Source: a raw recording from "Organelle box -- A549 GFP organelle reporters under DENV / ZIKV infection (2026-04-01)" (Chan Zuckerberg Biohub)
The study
Live A549 human lung adenocarcinoma cells, each well carrying one GFP-tagged organelle marker (SEC61B, TOMM20, EEA1 or CLTA), were filmed in 3D on a spinning-disk confocal. Wells were uninfected or given Dengue or Zika virus.

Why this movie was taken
It is one of 18 Dengue fields with the CLTA marker (wells D3 and D4), for comparison with 17 Zika and 17 uninfected fields; it was not chosen for its content. Left panel: GFP-CLTA, marking clathrin-coated vesicles, as a maximum projection that may miss part of the cells' depth, shown with gamma 0.7 and fixed contrast; the brightest parts can saturate. Right panel: label-free phase, one plane. Nothing shows which cells are infected, and no nuclear or membrane channel is displayed. Scale 0.352 µm per pixel. Four frames, at 0, 6, 12 and 18 h after the first; filming began a few hours after virus was added, exact delay and dose not given. Cells can move, divide or detach unseen between frames. Bleaching, drift and focus are not corrected. Fields of one well may overlap and are not independent replicates.

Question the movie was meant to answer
In a well given Dengue virus, do the clathrin marker's distribution and brightness, or the cells' shape, number and attachment, change over 18 h, and does any change differ from uninfected wells?

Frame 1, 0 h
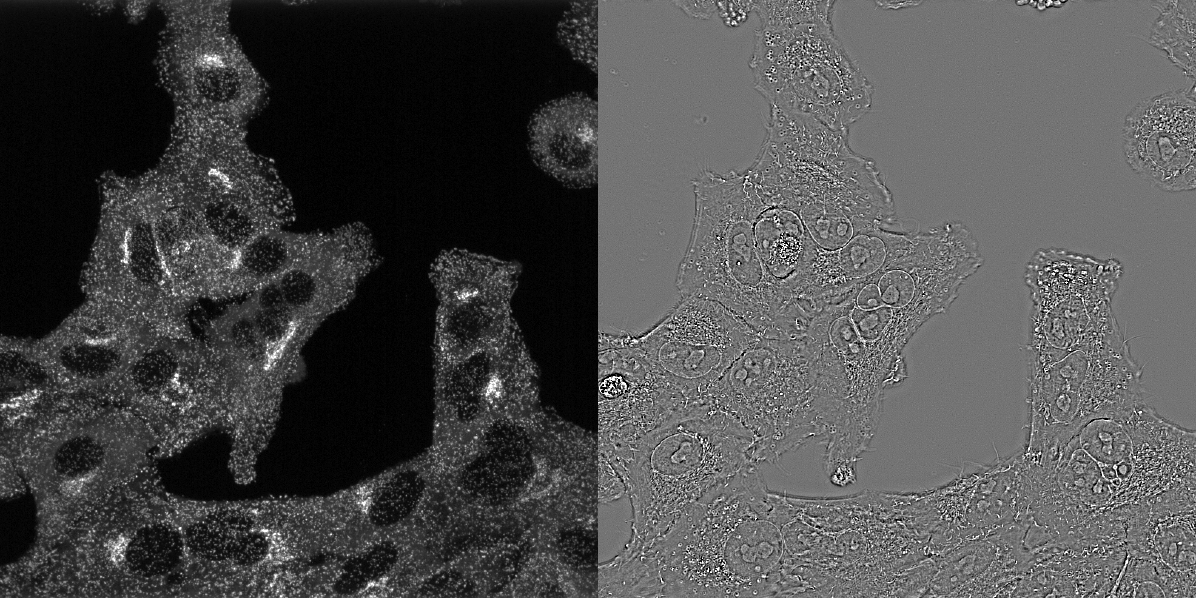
These A549 cells move cargo in clathrin-coated carriers, and GFP-tagged light chain A shows where the coats assemble. Clathrin triskelia build coated pits at the plasma membrane that pinch off and uncoat within about a minute; other coats form on endosomes and the trans-Golgi network, sorting cargo such as lysosomal enzymes. Both pools seem present here: fine puncta are scattered to the cell margins, and a bright ribbon or cluster sits beside many nuclei, probably trans-Golgi with nearby recycling endosomes. Puncta over the dark nuclei probably lie on membrane above or below them, since the projection collapses depth. The diffuse haze is probably unassembled cytosolic clathrin plus out-of-focus light.

In other work, dengue virus usually enters by clathrin-mediated endocytosis, then replicates on ER membranes and leaves through the Golgi. Filming began hours after virus was added, so much of the first entry has probably passed; the movie asks whether later infection disturbs clathrin or cell attachment.

The cells now look largely healthy, spread and joined in a patchy sheet with open gaps. One cell appears to hold several nuclei or a lobed one, and one round, granular body lies against a nucleus, perhaps an engulfed or overlying cell. Neither identifies infection.

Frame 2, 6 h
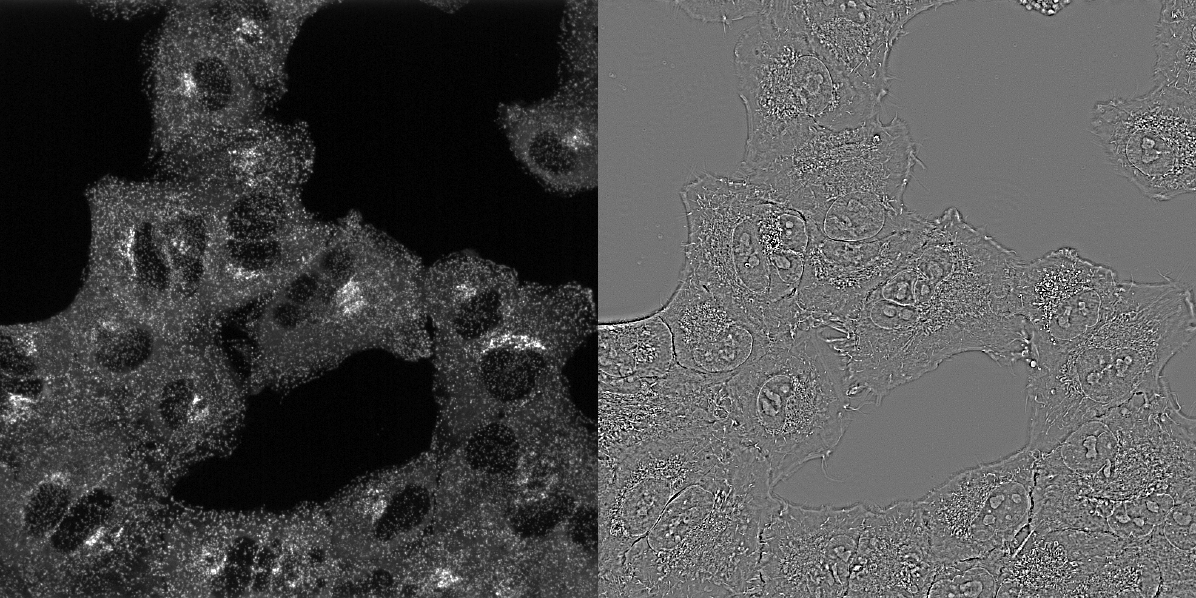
The cells are closing the open space by spreading and migrating, with no sign of cell loss; cells now cover about 64% of the field, up from 55%. The multinucleate cell, recognisable by its clustered nuclei, has withdrawn its long lower process and widened sideways, crossing a gap of roughly 20 to 40 µm until it meets the neighbouring column and turns an open bay into an enclosed hole. A narrow cleft remains at the new contact, so any junction there is probably still incomplete. The nearly round cell on the far side has flattened into an angular shape. Actin-driven protrusion and new substrate adhesion probably power this.

In the multinucleate cell, the bright clathrin ribbon has become a compact cluster of similar area, still on the side facing the contact, which probably reflects the Golgi rearranging as the cell changes shape. Elsewhere cells keep both pools, puncta to the margins and perinuclear clusters, so clathrin assembly continues without an obvious common shift. The engulfed-looking body shows no sign of digestion: granular cytoplasm with its own clathrin puncta now lies between two lobes that contain nucleoli. It is more probably cytoplasm held in the fold of a nucleus, or a small living cell nested in another.

Uninfected fields gained cover at a similar pace over the same six hours, so nothing here points to dengue.

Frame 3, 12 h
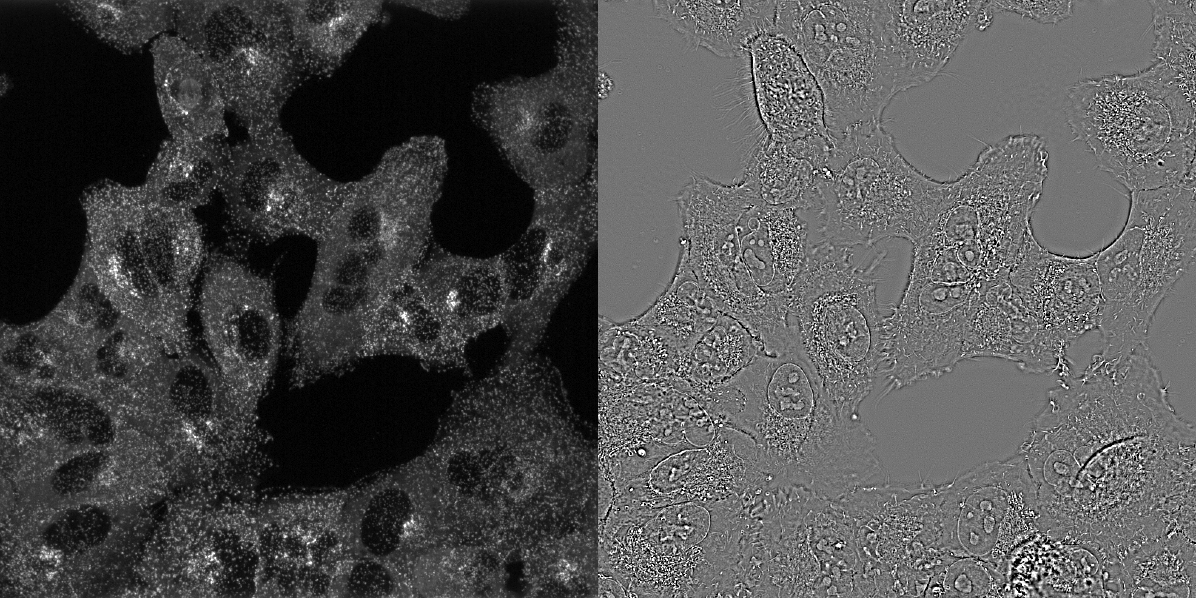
The cells are rearranging the sheet rather than simply filling its gaps, and one of them is dividing. Contacts form in some places and part in others while total cover still rises, to about 70% of the field. The multinucleate cell, with three dark nuclei in a row, has pushed a broad lobe into the upper space, probably by actin-driven protrusion, while a new hole has opened behind it. It now meets its neighbours on the far side along much of that border, and cells there have bridged to the once-isolated cell.

Near the top, a narrowed, thickened cell is almost certainly in mitosis. It has no nuclear shadow; instead, smooth GFP-CLTA fills an oval about 9 by 12 µm, as expected of clathrin on a spindle, where tagged CLTA is found in other cells [PMC7875487]. The fine fibres at its edge are probably retraction fibres that hold it to the substrate.

In the multinucleate cell, the compact clathrin cluster has loosened, its peak about a third dimmer than at 6 h. Adjacent cells keep bright clusters, so bleaching alone is unlikely; its trans-Golgi coats may have dispersed, or moved in depth.

A dense granular body at the bottom could be a dying or overlying cell. It does not identify dengue infection, and most cells remain spread with puncta throughout.

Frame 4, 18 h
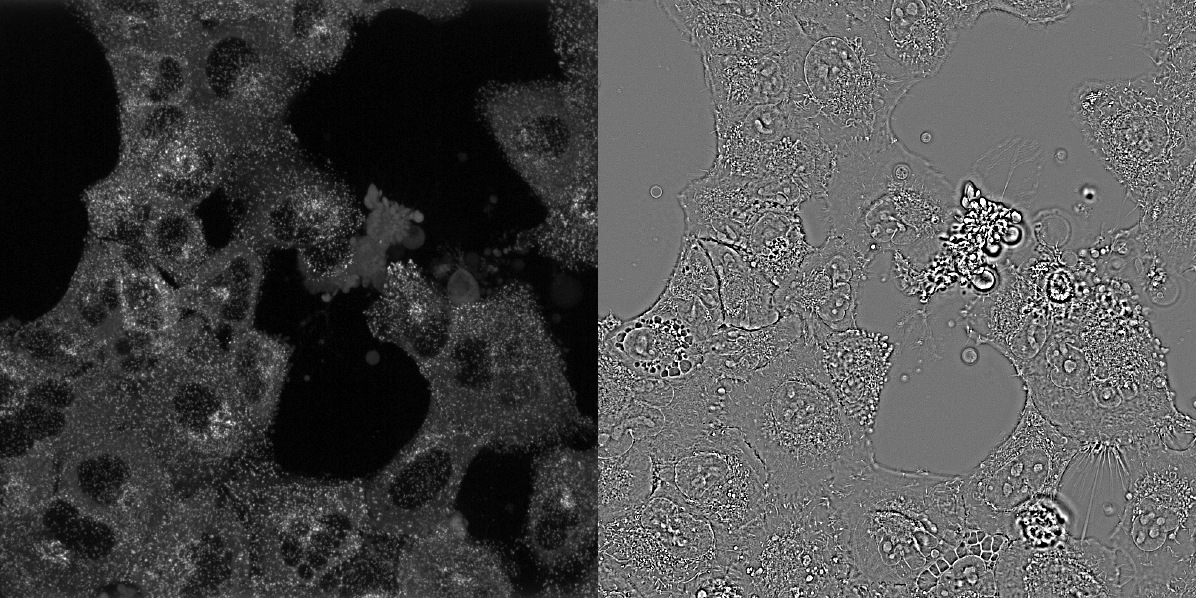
At least one cell has died, and the sheet has stopped gaining ground. The multinucleate cell's spread body is gone, and near its place lies a shrunken, heavily blebbed remnant, probably that cell, with thin fibres where its lobe probably adhered and round fragments nearby. The remnant keeps smooth GFP-CLTA but almost no puncta of its own, so its coats have probably disassembled. Blebbing suggests apoptosis, perhaps followed by secondary lysis. The loosening of its clathrin cluster at 12 h may have been an early sign, though the six-hour gap hides the sequence. A second, rounder puncta-free body sits on a neighbour, either a fragment or another dying cell. Lower down, cells have parted, leaving a new gap crossed by straight fibres, and cover slips to about 67% of the field.

Two spread cells now occupy the mitotic cell's area, probably its daughters. Vacuoles ring one nucleus on the left and crowd a cell near the bottom, suggesting local stress.

Most survivors keep puncta, but their perinuclear clusters are now dimmer and looser. Three uninfected fields kept brighter clusters, gained cover and showed no such remnant; two other dengue fields did show puncta-free, blebbed remnants. Dengue is therefore a fair suspect but unproven: A549 cells infected with dengue 2 showed no obvious change in morphology at 28 h in other work [PMC3966871], and failed division or imaging stress remain possible.

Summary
Clathrin coats gather cargo at the plasma membrane, trans-Golgi network and endosomes. At 0 h these A549 cells held both surface-like puncta and bright perinuclear ribbons, probably trans-Golgi with nearby endosomes, and formed a patchy sheet. By 6 h spreading cells had enclosed an open bay, as a multinucleate cell met its neighbours and its clathrin ribbon became compact. By 12 h contacts had formed in some places and parted in others; that cell's cluster had loosened and dimmed by about a third while adjacent cells kept theirs, and an upper cell was almost certainly in mitosis, with clathrin on its spindle. By 18 h a blebbed remnant, probably the multinucleate cell, lay near its former place with smooth GFP-CLTA but almost no puncta of its own. Two spread cells, probably daughters, occupied the mitotic site, vacuoles filled parts of two other cells, and a new gap had opened. Most survivors kept puncta, but perinuclear clusters were dimmer and looser. Motility, division and death thus ran side by side, with clathrin assembly continuing in most cells.

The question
The movie and six-field comparison answer partly. The brightest perinuclear clusters dimmed by about 38% over 18 h, as in a dengue field from the other well, against 1 to 16% in three uninfected fields. Puncta lost contrast to a similar extent in all of these, so bleaching or focus alone would not easily explain the difference, though depth and cell shape might. Cover rose from 55 to 70% by 12 h, then slipped to 67%, while every uninfected field kept gaining. Blebbed, puncta-free remnants appeared in all three dengue fields examined and in no uninfected one, although uninfected cells also rounded and retracted. This suggests a dengue-associated change without proving it: infected cells are unmarked, each condition rests on two wells, and net cell number is uncertain because cells cross the field edge.

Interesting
First, the multinucleate cell's clathrin cluster loosened (12 h) before the blebbed remnant appeared (18 h). Golgi dispersal may precede death, or the cell may have failed mitosis earlier; uninfected fields also hold multinucleate cells. I am moderately sure of the order, less of identity. Test with frequent imaging, a Golgi marker, a caspase reporter and dengue NS3 or E staining.

Second, the granular body among nuclei at 0 h was not visibly digested: by 6 h it was granular cytoplasm with clathrin puncta between nucleoli-bearing lobes. It could be cytoplasm in a folded nucleus or a living cell nested in another. Confidence is low; test with z-stacks, a DNA dye and a membrane dye.

Third, large vacuoles ring one nucleus and crowd a cell beside a dense body at 18 h, and none so large was seen in the uninfected fields at 12 or 18 h. Swollen endosomes, macropinosomes or dilated ER are possible, from infection or stress. Test with dextran uptake, the EEA1 and SEC61B wells, and blinded counts across all fields.

